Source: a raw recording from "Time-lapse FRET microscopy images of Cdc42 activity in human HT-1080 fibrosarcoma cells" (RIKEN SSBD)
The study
HT-1080 cells carrying a FRET sensor for Cdc42 (11 recordings) or Rac1 (8 recordings) were replated on collagen-coated glass for about 1 hour and filmed during spontaneous random migration. The collection was made to relate local GTPase activity to edge protrusion and retraction.

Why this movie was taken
It is one of the Raichu-Cdc42 recordings, not chosen for any event. The cell is in 10% serum with no recorded stimulus or drug. Widefield, 60x oil. Left, grey: CFP + FRET emission, the amount of membrane-targeted sensor, not activity. Right, same field and time: FRET/CFP ratio, reporting Cdc42 activity, blue (1.55) through green and yellow to red (1.96); brightness follows sensor intensity, and very dim areas are black. Each panel is 123 µm wide, 0.329 µm per pixel. 121 consecutive frames; the interval is uncertain (archive 10 min; about 1 min inferred as more likely), so count frames. Background was subtracted and channels smoothed, without bleaching correction: slow whole-cell colour drift may be technical, fine speckle is noise, and ratios at dim edges or debris are unreliable.

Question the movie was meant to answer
How, if at all, does local Cdc42 activity relate to movements of the cell edge?

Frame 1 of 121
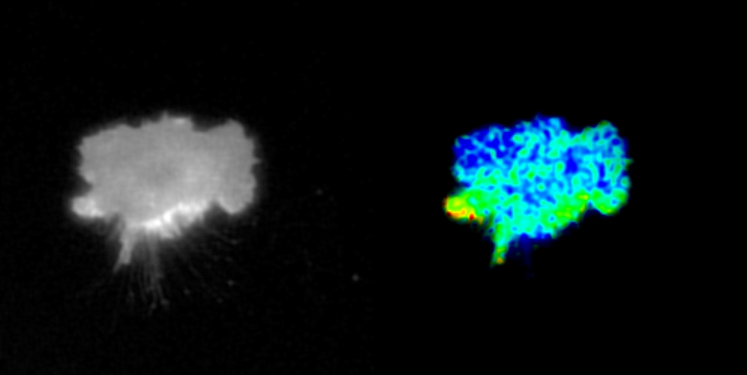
This HT-1080 fibrosarcoma cell, about 65 µm across, is crawling on collagen without an imposed cue, so any polarity must come from its own signalling, adhesion and contractility. Cdc42 sits on the membrane and cycles between GDP- and GTP-bound states, driven by GEFs and GAPs. In other work, the active form drives actin assembly through N-WASP–Arp2/3 and formins, and acts through PAK and MRCK on adhesion and myosin. In Raichu-Cdc42, GTP loading makes the sensor fold onto its effector domain and raises FRET, so the ratio reports the local GEF/GAP balance. The movie asks whether that balance tracks protrusion, retraction, both or neither.

The cell already looks polarised. A fan of thin retraction fibres, still anchored to the collagen, suggests that it recently withdrew from that side, where dense sensor signal along the margin probably reflects folded or thickened membrane. The opposite side is broad and scalloped, perhaps a lamellar front, though one frame cannot show movement. Cdc42 activity is highest on the fibre side, in a rounded side lobe, a short tapering process and patches along the margin, and lower across the broad side. High activity therefore need not mark the leading edge; whether these regions are retracting or about to protrude remains open.

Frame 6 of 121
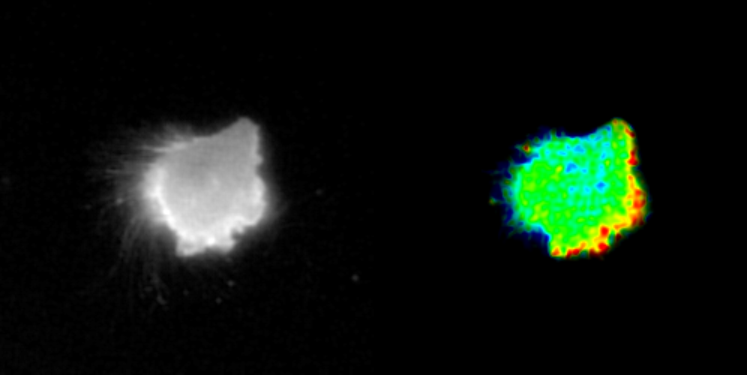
The cell is repolarising: it pulls in the flank bearing the old side lobe and builds a new front at the opposite corner. The withdrawing flank moves inward by roughly 15–20 µm, mostly after frame 2, drawing out fresh retraction fibres. Its sensor signal brightens as the body narrows, consistent with membrane and cytoplasm piling up. Actomyosin contraction and adhesion release, probably through RhoA–ROCK, would explain this.

Cdc42 activity rises at frame 2 in the notched margin beside the old fibre fan; this margin fills by frame 3 and has advanced about 9 µm by frame 6, suggesting local GEF-driven actin assembly. Activity then spreads along the adjoining side, which moves little, so activity is not a simple readout of speed. The retracting flank also keeps active patches through frame 5, then largely loses them. The whole-cell rise could be technical, but the edge gradient is more convincing.

The broad scalloped side, earlier called a possible front, was not sustained as one; much of it has withdrawn.

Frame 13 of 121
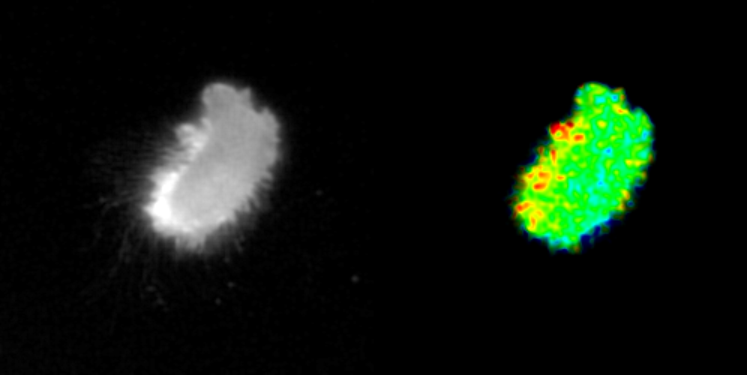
The cell elongates as one active corner becomes a front, while Cdc42 activity moves around that corner, from the side facing away from the fibre fan to the flank that has just withdrawn. The corner extends a rounded lobe roughly 12 µm by frames 10–11, with high activity at its tip. It all but stops advancing while still active and loses that activity over frames 12–13, so inactivation follows the stall, perhaps as GAPs overtake GEF input.

The rest of the formerly active margin gains another 5 µm or so and stays active through frame 9. It fades at frame 10 while still extended, is quiet by frame 11, and pulls back about 10 µm by frame 13, its rearward part carrying short, low-ratio fibres. Here activity is low before the main withdrawal.

The fibre-bearing flank instead gains activity from frame 11. Its dense sensor ridge had a low ratio at frame 6, so thickness alone is a poor explanation, and opposite changes on the two sides argue against bleaching. In a notch on this flank, activity is high at frame 12 and a small lobe pushes out at frame 13, resembling the earlier notch filling; Cdc42-driven actin assembly is a plausible cause.

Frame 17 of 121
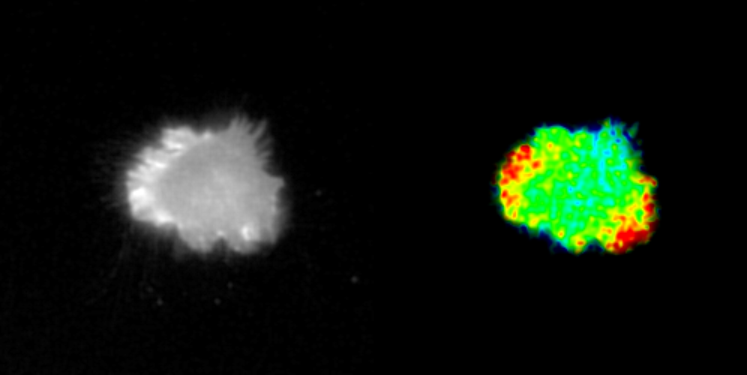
The cell drops its front and swings its long axis toward two opposing active margins. The corner lobe, already stalled, grows quieter at frame 14 while still nearly in place, then turns spiky and withdraws about 12 µm by frame 17, leaving fibres behind. Low Cdc42 activity therefore precedes this collapse. Contraction probably won once actin assembly had faded, perhaps through RhoA, which this sensor cannot see.

The flank facing away from the old fibre fan switches on again: patches appear with small teeth at frame 14, merge into a band at frame 15, and a broad lobe advances roughly 12 µm by frame 17, most active at its leading corner. Activity and protrusion begin too close together to order.

On the fibre-bearing flank, the notch lobe grows and joins its neighbours as the active margin moves outward. Two fronts now coexist, so neither has yet suppressed the other.

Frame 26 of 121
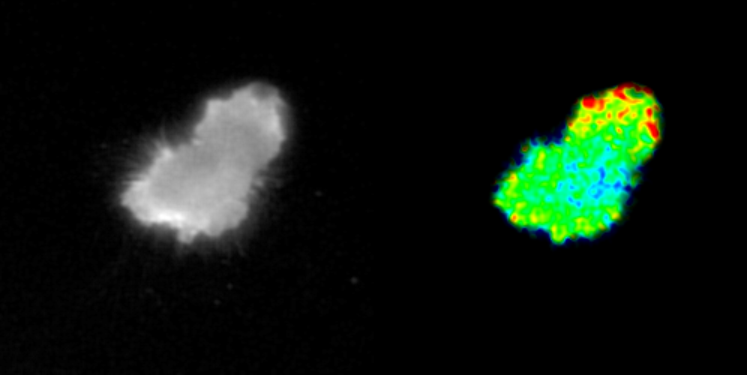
The cell resolves its rival fronts by abandoning both and rebuilding one at the corner that collapsed by frame 17. On the fibre-bearing flank, the active lobe extends into a point by frame 21, then shortens and loses activity by frame 23.

On the opposite flank, the zone of highest Cdc42 activity moves along the edge, from the far corner at frames 17–19 toward the collapsed corner by frame 21. The far corner is quiet at frame 21 while nearly in place, then withdraws by frame 23. The adjoining margin quiets by frame 23 and retracts roughly 10 µm by frame 25, again with low activity before the main collapse.

The spiky remnant shows a modest rise at frame 21, becomes a lobe with active patches by frame 23, and advances about 15 µm by frame 26. Activity could have spread laterally through positive feedback, although separate activation is possible. Surviving adhesions may have aided re-extension. Competition for shared GEFs or membrane tension could explain why one front now dominates.

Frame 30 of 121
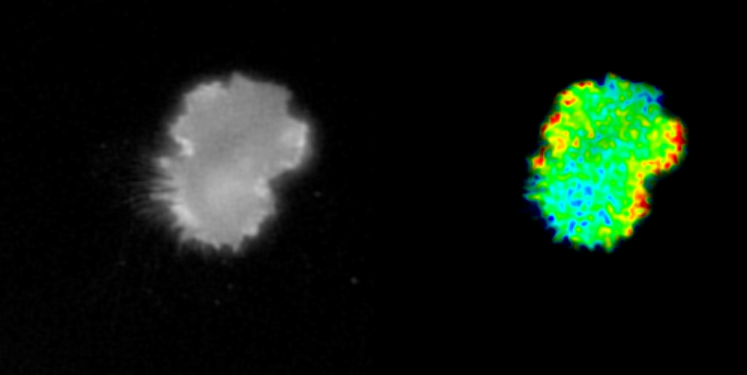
The cell splits its single front into several flank protrusions while its tail lets go. The rebuilt corner advances another 5–6 µm to frame 28 with Cdc42 active along its rim. By frame 29 the tip has partly quieted and turned jagged, and by frame 30 it is quiet and has slipped back about 4 µm, so activity loss and withdrawal nearly coincide.

Both sides of this corner stay active and spread. One grows from a small hot bump at frame 27 into a lobe, while the other pushes into the notch beside the tail. On the tail margin below that lobe, patches of activity appear at frame 27 just as the edge starts to creep out by 1–2 µm per frame, and its advance quickens to 2–3 µm per frame at frames 29–30. Activation and protrusion therefore start together here, which fits actin-driven protrusion without showing which comes first. The opposite tail corner, quiet from frame 27, retracts over 10 µm and leaves long fibres, probably through contraction and adhesion release.

The dominance I inferred at frame 26 was brief: weakening at the tip may have freed GEFs or eased tension for the flanks.

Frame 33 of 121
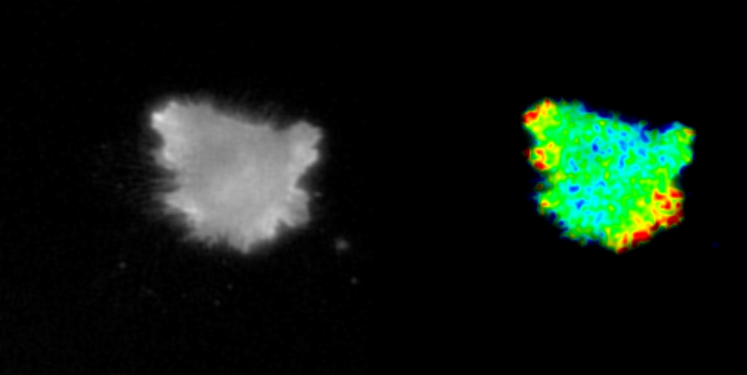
The cell is reversing its polarity: the rebuilt corner gives way while part of the former tail becomes the strongest front. The corner's quiet edge continues the withdrawal begun by frame 30, falling back roughly 12–15 µm, fastest between frames 31 and 32, and leaving short fibres at sites probably still adherent. Low Cdc42 activity before the main collapse fits earlier episodes; contraction probably drives it.

The rounded flank lobe has an active rim through frame 31, weakens at frame 32 and is mostly quiet at frame 33, yet it still holds its extended position. Activity is now concentrated along the neighbouring tail margin, which has advanced about 12 µm. Around the tail end, a small active spot at frame 32 becomes a band at frame 33 as the edge moves out slightly, suggesting lateral spread of GEF-driven activation, although independent activation is possible.

The opposite flank keeps a smaller active lobe that extends about 6 µm, so the reversal is incomplete.

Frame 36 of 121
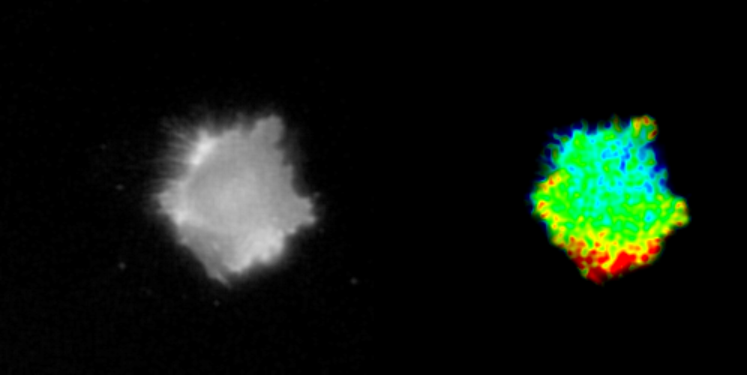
The cell completes most of the reversal begun by frame 33, consolidating a broad front around the former tail while both competing flank lobes collapse. The spot of Cdc42 activity at the tail end becomes a small, highly active nub at frame 34. By frame 36 it has advanced roughly 11 µm, and activity has spread into the adjoining, previously quiet, spiky margin as that edge fills in. The corner at the other end of the front cools but holds its place, so active Cdc42 shifts around the edge, probably through local GEF recruitment with GAP shutdown behind.

The opposite flank's lobe loses most of its activity at frame 34 while still extended, and the rounded lobe is quieter still. Both pull back about 10 µm, mainly between frames 34 and 36, leaving fibres and, on the former side, a dense low-ratio ridge. This again fits activity loss preceding contraction-driven withdrawal.

A small rear lobe warms at frame 36, possibly another rival front.

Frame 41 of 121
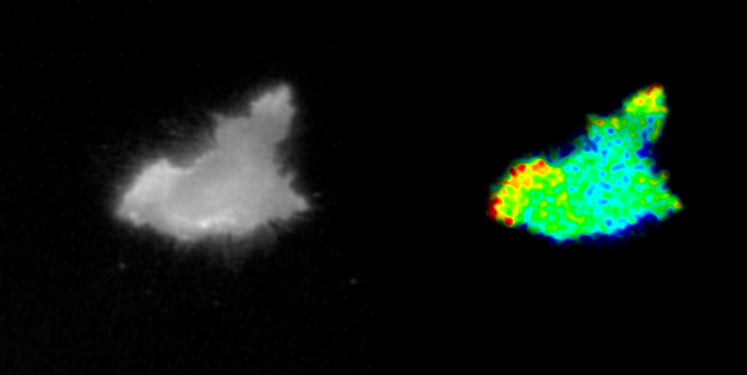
The cell abandons the front it had just consolidated and stretches between two protrusions. At the former tail, the tip stops advancing at frames 36–37 while still highly active. Cdc42 activity then falls at frames 37–38 and is low by frame 39 with the tip still extended. The tip slips back about 3 µm at frame 40, then about 8 µm more at frame 41, leaving fibres and a dense, low-ratio ridge. Inactivation clearly precedes this collapse, but it follows the end of protrusion, so losing active Cdc42 is unlikely to be what halted the advance. Membrane tension or another regulator such as Rac1, which is not reported here, may have stopped it before contraction prevailed.

Meanwhile, activity strengthens on the adjoining flank, which already had patches at frame 36. It advances steadily, roughly 13 µm in all, and partly re-covers the fibre-strewn ground. As the zones overlapped at frame 37, activity may have spread along the edge, though separate activation is possible.

The small rear lobe does become a rival: it stays active and extends about 12 µm through frame 40, then stalls. Beside it, an active spot at frame 40 precedes a little shoulder at frame 41. The quiet margin between the two protrusions withdraws, so the two fronts pull the cell in different directions.

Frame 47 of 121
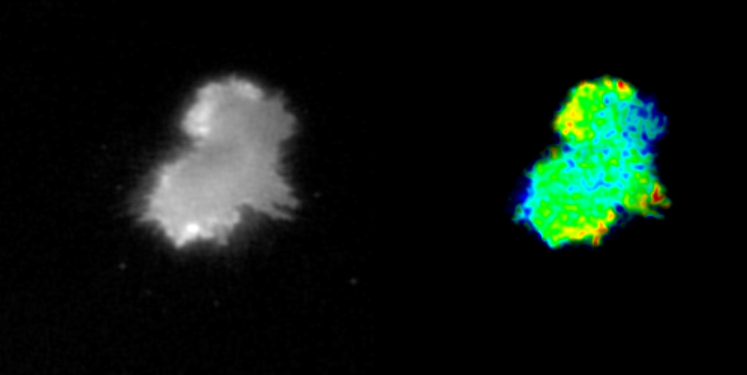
The cell ends its two-way stretch by shifting both fronts sideways. The flank front advances about 3 µm to frames 43–44, but its tip loses Cdc42 activity at frame 44 and is quiet at frame 45 while still extended. It slips back about 4 µm at frame 46 and a further 6 µm at frame 47, again placing inactivation before the main collapse, though after the advance had stalled. Activity persists just around the edge, where a lobe pushes about 6 µm onto the old fibre ground before stalling.

The shoulder beside the rear lobe becomes the strongest front: its activity rises through frame 43 and it grows outward about 12 µm. As it strengthens, the neighbouring rear lobe falls quiet and turns jagged but slips back only slowly, about 5 µm by frame 47, so low activity permits withdrawal without forcing a fast collapse; surviving adhesions may hold it. Lateral GEF-driven spread with GAP shutdown behind could explain both shifts, as could competition for GEFs. Late hot spots on the spiky tail corner are tentative because thin processes give unreliable ratios.

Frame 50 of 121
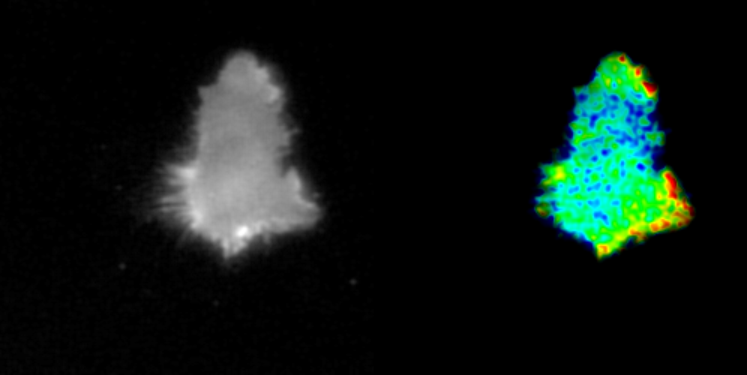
The cell turns its spiky tail corner into a strong front, so the hot spots I called tentative at frame 47 did mark real activation. Cdc42 activity spreads along both faces of the corner and into the notch beside it at frame 48. By frame 49 the notch has filled into a solid wedge with an intensely active rim, and the corner has advanced about 8–9 µm by frame 50. This order fits GEF-driven Cdc42 promoting actin assembly, which probably fills in between surviving adhesive processes.

The shoulder front narrows and shifts toward its apex, which extends a similar distance with activity at the tip and on one side. Its outer side cools at frame 48, is quiet by frame 49, then pulls in.

The former flank front keeps collapsing, by about 8 µm more, leaving fibres. A small active nub there at frame 49 fades without producing a lobe, so local activation does not guarantee protrusion where contraction probably dominates.

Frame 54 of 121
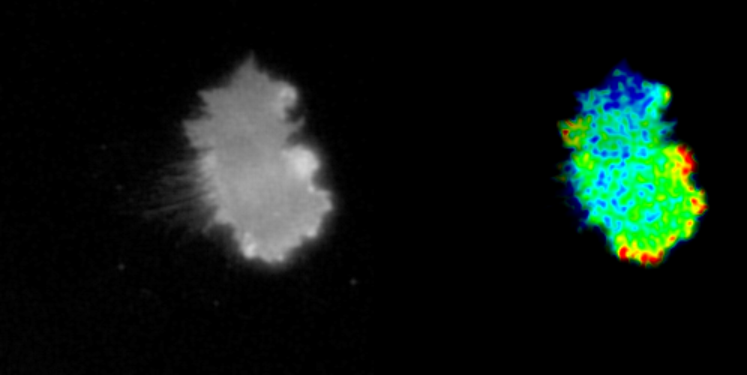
The cell consolidates the former spiky corner as its main front while the opposite apex shuts down. The high Cdc42 activity at the corner widens at frames 51–52 into a thick band reaching both neighbouring margins. The band then breaks up, and by frame 53 activity sits in three lobes. One has climbed roughly 8 µm along the flank, and another, with strong hot spots, pushes out about 3–4 µm between frames 52 and 53. The corner itself advances some 5 µm, then cools as the lobes on either side stay active. This fits lateral GEF-driven spread with turnover behind, though separate activation is possible. The upper lobe is dense in sensor, probably a ruffle.

The apex gains about 2–3 µm, loses most activity at frame 52 and is quiet at frame 53, yet slips clearly only at frame 54: inactivation again comes before the main withdrawal. The fibre-bearing flank withdraws roughly 10 µm, probably under actomyosin tension. Higher on it, a small active patch at frame 53 grows into a spiky lobe by frame 54, perhaps a new rival.

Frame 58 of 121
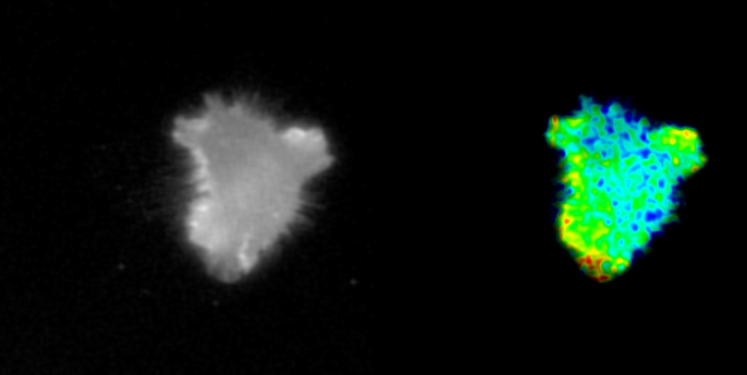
The cell swings its main front around the corner, onto the fibre-bearing flank that had just withdrawn. A spot of Cdc42 activity appears there at frame 55, about when the withdrawn edge begins to fill in. At frame 56 it joins the corner's active zone, and by frame 58 this margin has advanced about 8–10 µm and the corner tip about 5–6 µm. The close timing fits local GEF activation promoting actin assembly, perhaps spread laterally from the corner, but does not show which came first.

On the opposite flank, the lobe with strong hot spots cools at frame 55 while almost in place, then withdraws roughly 8 µm, leaving fibres. Its dense upper neighbour extends about 5–6 µm with an intensely active rim, then loses most activity at frame 58 while still extended. Inactivation clearly precedes retraction in the first lobe; the second has yet to retract.

The quiet apex collapses a further 12 µm, probably by contraction. The small rival near it gains about 4 µm, then stalls and cools.

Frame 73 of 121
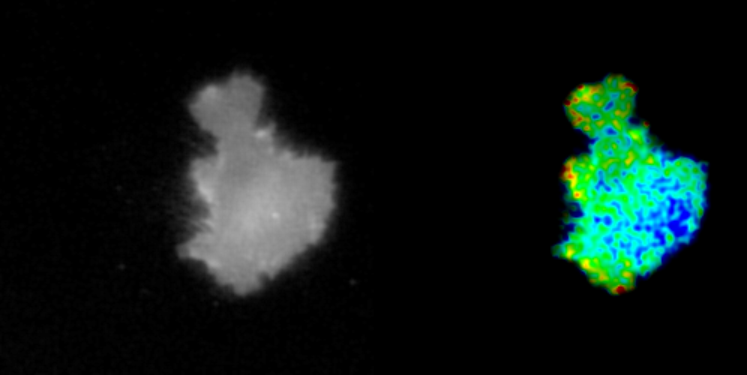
The cell goes through two more front changes: it replaces the fibre-bearing-flank front with one on the opposite flank, then abandons that for a lobe at the old apex. The fibre-bearing flank advances about 9 µm by frame 61, but its Cdc42 activity weakens at frame 63 and is low by frame 65 while it is still largely extended and dense in sensor; by frame 68 it has withdrawn over 10 µm, leaving fibres. The dense lobe already cooling at frame 58 has collapsed by frame 61.

On that opposite flank, active patches at frame 63 precede the main advance and merge into an intense band by frame 68 as the margin moves out 15 µm or more. The advance stops at frame 68 with the band still intense. The band is mostly gone at frame 71, yet the edge barely retreats by frame 73, so surviving adhesions may hold it.

The apex margin, quiet and withdrawn at frame 65, shows an active spot at frame 66 before it moves, carries a highly active lobe at frame 68 that extends about 9 µm more by frame 71, then broadens. Positive feedback at a new site is plausible, perhaps aided by released GEFs. Weaker activity also returns near the corner and on the fibre-bearing flank.

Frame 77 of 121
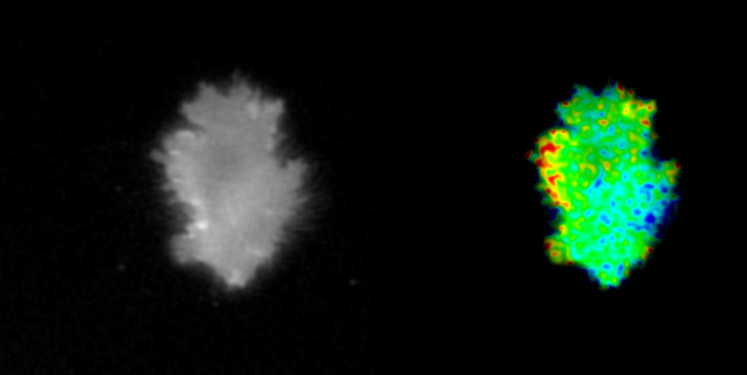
The cell turns its front back onto the fibre-bearing flank while the opposite flank finally lets go. That opposite flank stopped advancing by frame 68 and lost most of its Cdc42 activity by frame 71, but withdraws mainly between frames 74 and 76, by roughly 8–9 µm, leaving a fringe of fibres. Adhesions probably held it for a few frames before contraction won, so inactivation again comes before withdrawal, here with a longer lag.

The fibre-bearing flank already has an active patch at frame 73. The patch becomes a toothed, intensely active point at frame 75, then a band along the margin by frame 77, as the edge advances about 12 µm over old fibre ground. This fits sustained GEF input driving actin assembly and spreading along the edge.

The apex lobe cools but nearly holds its reach. Its neck thickens as a small active bump on one side grows into a spike at frame 75 and the gap fills. The corner warms and extends about 2–3 µm by frame 75, then loses activity and slips back by frame 77.

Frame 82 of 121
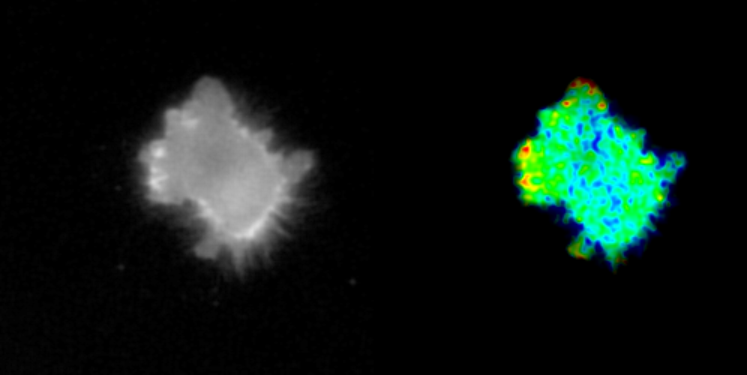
The cell splits its polarity among several short-lived protrusions. The fibre-bearing flank stays the main front: it gains about 5 µm and rounds into a lobe, while Cdc42 activity shrinks to patches at its rim. The small lobe beside the tapered end loses activity at frame 78 while still nearly extended, then withdraws, about 5 µm in all by frame 80.

The tapered end first slips back, then revives: a warm spot at frame 78 becomes an active lobe at frames 79–80. Activity persists at its tip at frame 81, yet by frame 82 the end has collapsed into a dense, low-ratio ridge with fibres. Inactivation and retraction cannot be ordered here; strong contraction may have overridden protrusion.

The broad opposite end, already cool by frame 78, withdraws fastest between frames 80 and 81. An active spot there at frame 81 then precedes a smooth lobe, about 5 µm long and most active at its tip, consistent with Cdc42-driven actin assembly. The narrow process on the opposite flank is quiet but still extended.

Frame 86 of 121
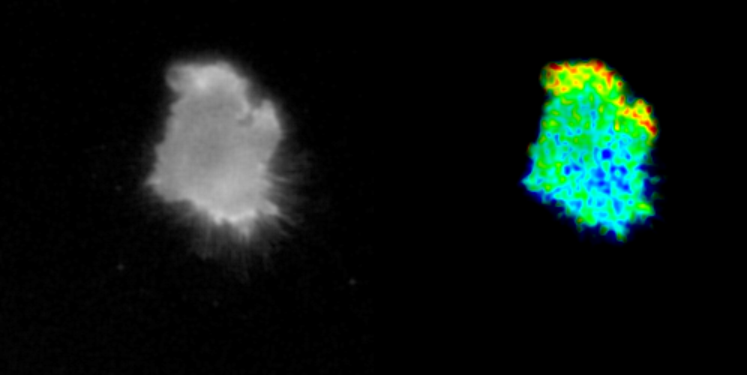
The cell repolarises again, moving its main front from the fibre-bearing flank to the smooth lobe at the broad end. Cdc42 activity, confined mostly to this lobe's rim at frames 82–83, fills much of its outer part by frame 84. The lobe then extends and widens, gaining about 6 µm at its tip and roughly doubling in width by frame 86. This order suits GEF-driven Cdc42 promoting actin assembly.

On the adjoining flank, the quiet narrow process retracts about 6 µm at frame 83 and 8–9 µm by frame 84, inactivation again preceding collapse. A neighbouring bump, quiet at frame 82, warms at its tip as it begins growing, so the two cannot be ordered. It then becomes an active shoulder, nearly joining the main front; merging by lateral spread is plausible.

The fibre-bearing flank fades at frame 83 while still extended, then narrows to a point as part of its edge withdraws about 6 µm. The fibre-fringed rear stays quiet overall; a patch there at frame 85 fades without making a protrusion.

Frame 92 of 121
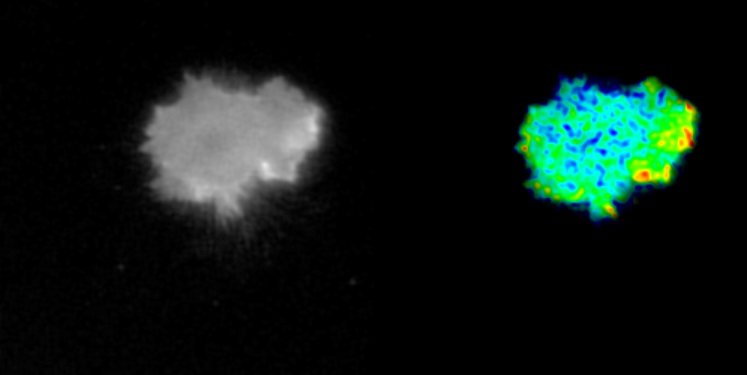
The cell swings its front from the broad-end lobe onto the neighbouring shoulder, turning its long axis. The lobe gains about 5 µm by frame 88, and its Cdc42 activity briefly runs continuously into the shoulder, but instead of merging lastingly the two zones part. The lobe stops advancing at frame 88 while still active; it is cooler at frame 89 and quiet at frame 90, nearly fully extended, then drops about 5 µm at frame 91 and more at frame 92, leaving short fibres. Inactivation again precedes the main withdrawal, probably by contraction, but follows the stall.

The shoulder keeps an active rim and advances roughly 15 µm, widening over old fibre ground, as expected if sustained GEF input keeps driving actin assembly. By frame 92 its activity has broken into two patches and the upper part has cooled. Lateral spread or competition for GEFs could explain the handover.

The fibre-bearing flank warms at frames 87–88 and pushes out a toothed edge, about 4 µm further by frame 90, then stalls as activity fades. The rear draws in with only brief hot spots.

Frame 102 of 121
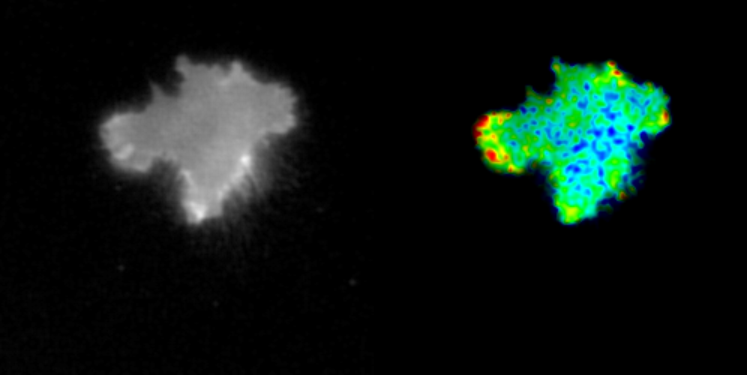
The cell drops the shoulder front and, after a burst of small protrusions, builds its strongest front at the opposite corner. The shoulder's outer margin is quiet and jagged at frame 94 while still nearly in place, then withdraws to about 9 µm behind its frame-92 position by frame 97, again with low Cdc42 activity before the main retreat. Its other patch, dense in sensor, stays active and fills the notch beside the fibre-fringed tail by frame 97. It cools at frame 99, and that edge then draws in.

At the opposite corner, an active spot at frames 92–95 hardly moves the edge and then shifts along it. The strong lobe grows there only from frame 98, about 13–15 µm by frame 102, together with renewed activity that ends as an intense rim. This fits GEF input driving actin assembly, but the early spot cannot be tied to the later lobe. The spiky margin between the two ends sprouts active-tipped fingers at frame 97. One broadens into a lobe, then cools, while another shortens. Beyond them, a hot corner at frames 99–100 grows back over ground the shoulder vacated. Contraction of the quiet flanks probably carves the star-like shape, with these fronts still competing.

